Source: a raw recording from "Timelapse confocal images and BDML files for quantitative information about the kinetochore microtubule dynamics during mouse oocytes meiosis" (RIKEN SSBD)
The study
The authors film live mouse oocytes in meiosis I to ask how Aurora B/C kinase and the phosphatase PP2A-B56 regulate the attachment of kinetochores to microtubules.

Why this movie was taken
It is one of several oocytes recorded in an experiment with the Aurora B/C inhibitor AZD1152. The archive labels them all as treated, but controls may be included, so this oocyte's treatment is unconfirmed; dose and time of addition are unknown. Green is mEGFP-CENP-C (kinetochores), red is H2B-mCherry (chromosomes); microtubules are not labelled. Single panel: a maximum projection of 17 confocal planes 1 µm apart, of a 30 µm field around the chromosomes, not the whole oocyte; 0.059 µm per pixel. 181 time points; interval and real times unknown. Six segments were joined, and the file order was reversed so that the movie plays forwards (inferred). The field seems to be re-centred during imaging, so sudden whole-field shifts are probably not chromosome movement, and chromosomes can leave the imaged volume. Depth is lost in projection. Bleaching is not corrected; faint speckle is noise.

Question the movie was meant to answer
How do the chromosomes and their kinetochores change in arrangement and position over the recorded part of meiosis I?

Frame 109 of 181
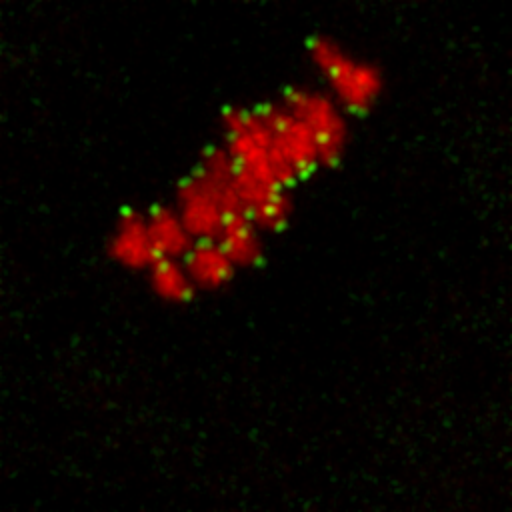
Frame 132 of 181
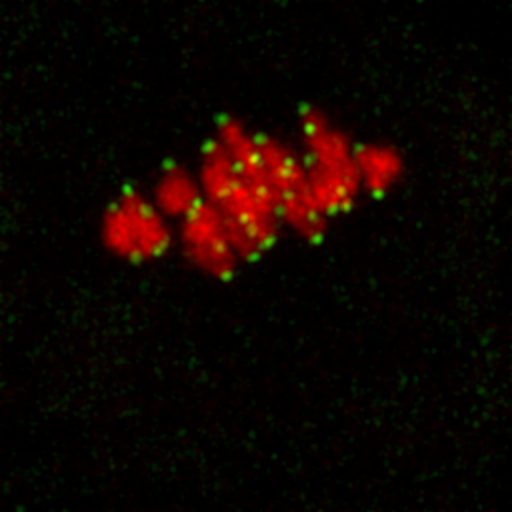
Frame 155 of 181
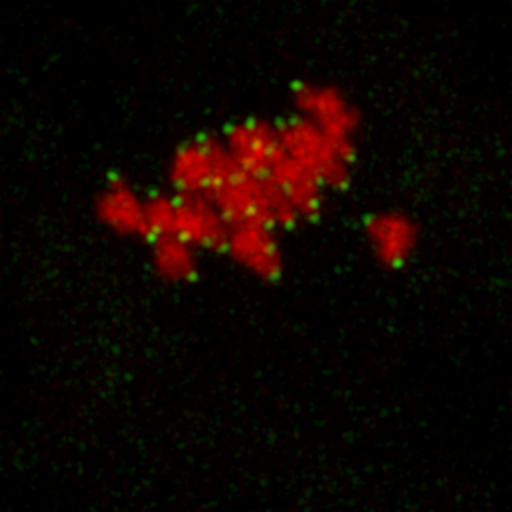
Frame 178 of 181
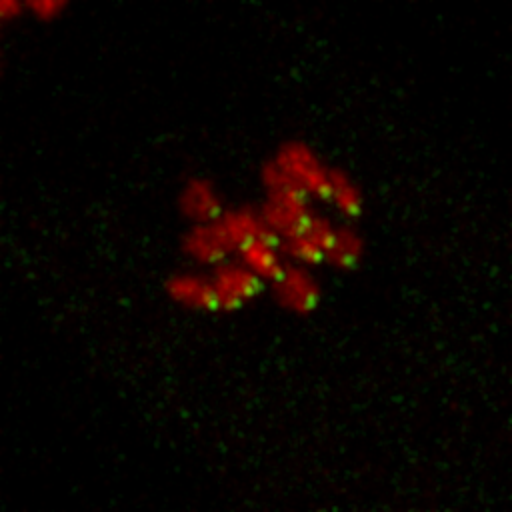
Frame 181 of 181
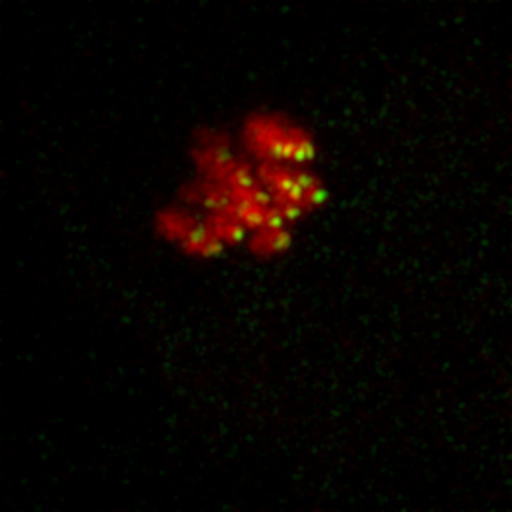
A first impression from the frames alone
An off-plate bivalent appears to divide in place, so one homologue leads its set and the other starts inside the wrong half. At frame 170 a bivalent stands off the upper-left face, and the notes see it there at 174. At frame 175 a lone chromosome lies ahead of the left set, focus leading. Another lies near that set's inner edge but turns its focus toward the opposite set. These could be the two homologues of the stray, divided normally from an off-centre start. Anaphase would then have begun despite misalignment, showing that checkpoint satisfaction need not require a tidy plate. Their link is inferred from geometry, not tracked.

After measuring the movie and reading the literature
Off-centre chromosome pair divides where it stands
In one mouse egg cell, a chromosome pair lying about 5 µm off the middle of the chromosome plate most likely split in step with the others, one partner leading its group and the other trailing about 6 µm behind the opposite group it joined.

The tests the checkpoint claim needs cannot be run: no microtubules, Mad2 or APC/C activity are recorded, treatment is unconfirmed, and depth is lost. What follows concerns geometry in one event, in one oocyte.

A mouse oocyte normally enters anaphase I from a plate of 20 bivalents. Here one bivalent stood off the upper-left face from frame 170 to 174, its centre finally 4.7-5.4 µm from the middle depending on the reference. One focus faced outwards and the other the plate, within about 7 degrees of the spindle axis in the last three frames, which suggests bi-orientation. At 174 its foci moved apart just as the other foci began to spread.

At 175 a chromosome leads the left set locally, though by only about 0.6 µm along the overall axis. Another lies by that set's inner edge with its focus towards the right set, 5.9 µm behind the right set's mean.

Are these the stray's two homologues? Of 361 possible left-right pairs, theirs has the midpoint nearest to where the bivalent had been (1.2 µm; next best 2.5 µm), nearly along the axis. Choosing two extreme chromosomes favours such a match, so it is support rather than proof. Their projected H2B signals are each roughly half the bivalent's. A lone chromosome then trails the right set by 6.1 and 5.8 µm and merges with it by 180-181, which argues against travel with the left set. Against the link, direct registration of the right set was poor and missed the trailing focus by 1.5 µm. Up to 20 foci are counted in each set, but never 20 and 20 in the same frame. Identity across one frame step remains inferred, about 85% likely.

The trailing chromosome's lag stays constant while the sets move from 11.8 to 21.2 µm apart. It therefore keeps pace from a displaced start, unlike a chromosome being held back, although merotely cannot be excluded without microtubules.

Of three other movies, none yielded a traced pair. L5 starts anaphase from an untidy plate and has one 6.2 µm trailer; L6 starts from a compact plate and has none; L9 never divides in an orderly way.

Projection could hide foci or blur depth, but not create an isolated bivalent over five frames or an isolated trailer over several.

Anaphase beginning with a misaligned bivalent is established in mouse oocytes: papers opened say that several misaligned bivalents do not affect meiosis I timing (PMC5665484; also PMC3898714, PMC6416240). The source paper could not be checked. What is added is one traced example of the resulting leader and trailer.

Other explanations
(1) Leader and trailer come from different bivalents. For: one-frame step, crowding, extreme-pair selection. Against: best of 361 midpoints, 1.2 versus 2.5 µm, with matching lateral position and axis. About 12%.
(2) The inward-facing chromosome belongs to the left set (non-disjunction or depth overlap). For: lies at that set's edge. Against: focus faces right; left-set registration predicts (183,193) px at 176, where no isolated chromosome is seen; a lone one trails and joins the right set. About 2%.
(3) A merotelic or late-resolving laggard. For: trails by about 6 µm; attachments invisible. Against: lag stays 5.9, 6.1, 5.8 µm while the sets go from 11.8 to 21.2 µm apart, so it keeps pace from a displaced start. Reduced, not excluded: about 5%, may coexist with the main reading.
(4) Projection artefact. Depth overlap could hide foci or misplace the inner chromosome relative to the left set, but cannot create an isolated bivalent in five frames or an isolated trailer in several. Under 3%. Re-centring is irrelevant since positions are relative.
(5) Checkpoint weakened by drug rather than normally satisfied. Untested; perhaps 20%. L4 aligns and divides unlike L9, which hints at control. Affects only the checkpoint claim.

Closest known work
Nearest opened: PMC5665484 (passages): several misaligned bivalents have no impact on timing of meiosis I (citing Lane 2012). Same conclusion; a DNA-damage study, no homologue geometry in the passages read.
PMC6416240 (passages opened): a few erroneous attachments do not inhibit anaphase in MI oocytes; misaligned bivalents are common up to 2 h after cyclin B1 destruction begins. Same context; no stray homologues traced in the passages read.
PMC3898714 (passages opened): meiosis I unaffected by rare achiasmatic chromosomes or misaligned bivalents. Same conclusion.
PMC3220673 (passages opened): a single bivalent can keep the checkpoint active in half-oocytes; concerns checkpoint strength, not off-centre bi-oriented bivalents.
PMC7072534 (passages opened): biorientation and APC/C activation proposed to be independently timed.
PMC12457643 (passages opened): alignment and stretching with reduced KIF11; nothing on off-plate division in the passages read.
Lane, Yun and Jones 2012 Development (not opened; title from reference lists): APC activation predicted by attachment, not bivalent alignment or tension.
Left as new: only the one-event trace of a stray bivalent's homologues as matched leader and trailer.

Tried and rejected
Rigid registration of foci 175-176 and 176-177 was too loose (mean cost about 9 px with a 15 px cap; 10-14 matches) and is not used as proof. A first 20:20 statement combined two frames; a threshold sweep shows no single frame with 20 and 20, so it was narrowed. The small H2B blob near (210,287) at 175 as origin of the 176 straggler: shifted with the right set it better fits that set's lowest-left chromosome (inference). Tracing L5 homologues: several edge bivalents at once, pairing ambiguous. Not possible here: z-stacks, faster imaging, Mad2, microtubules.

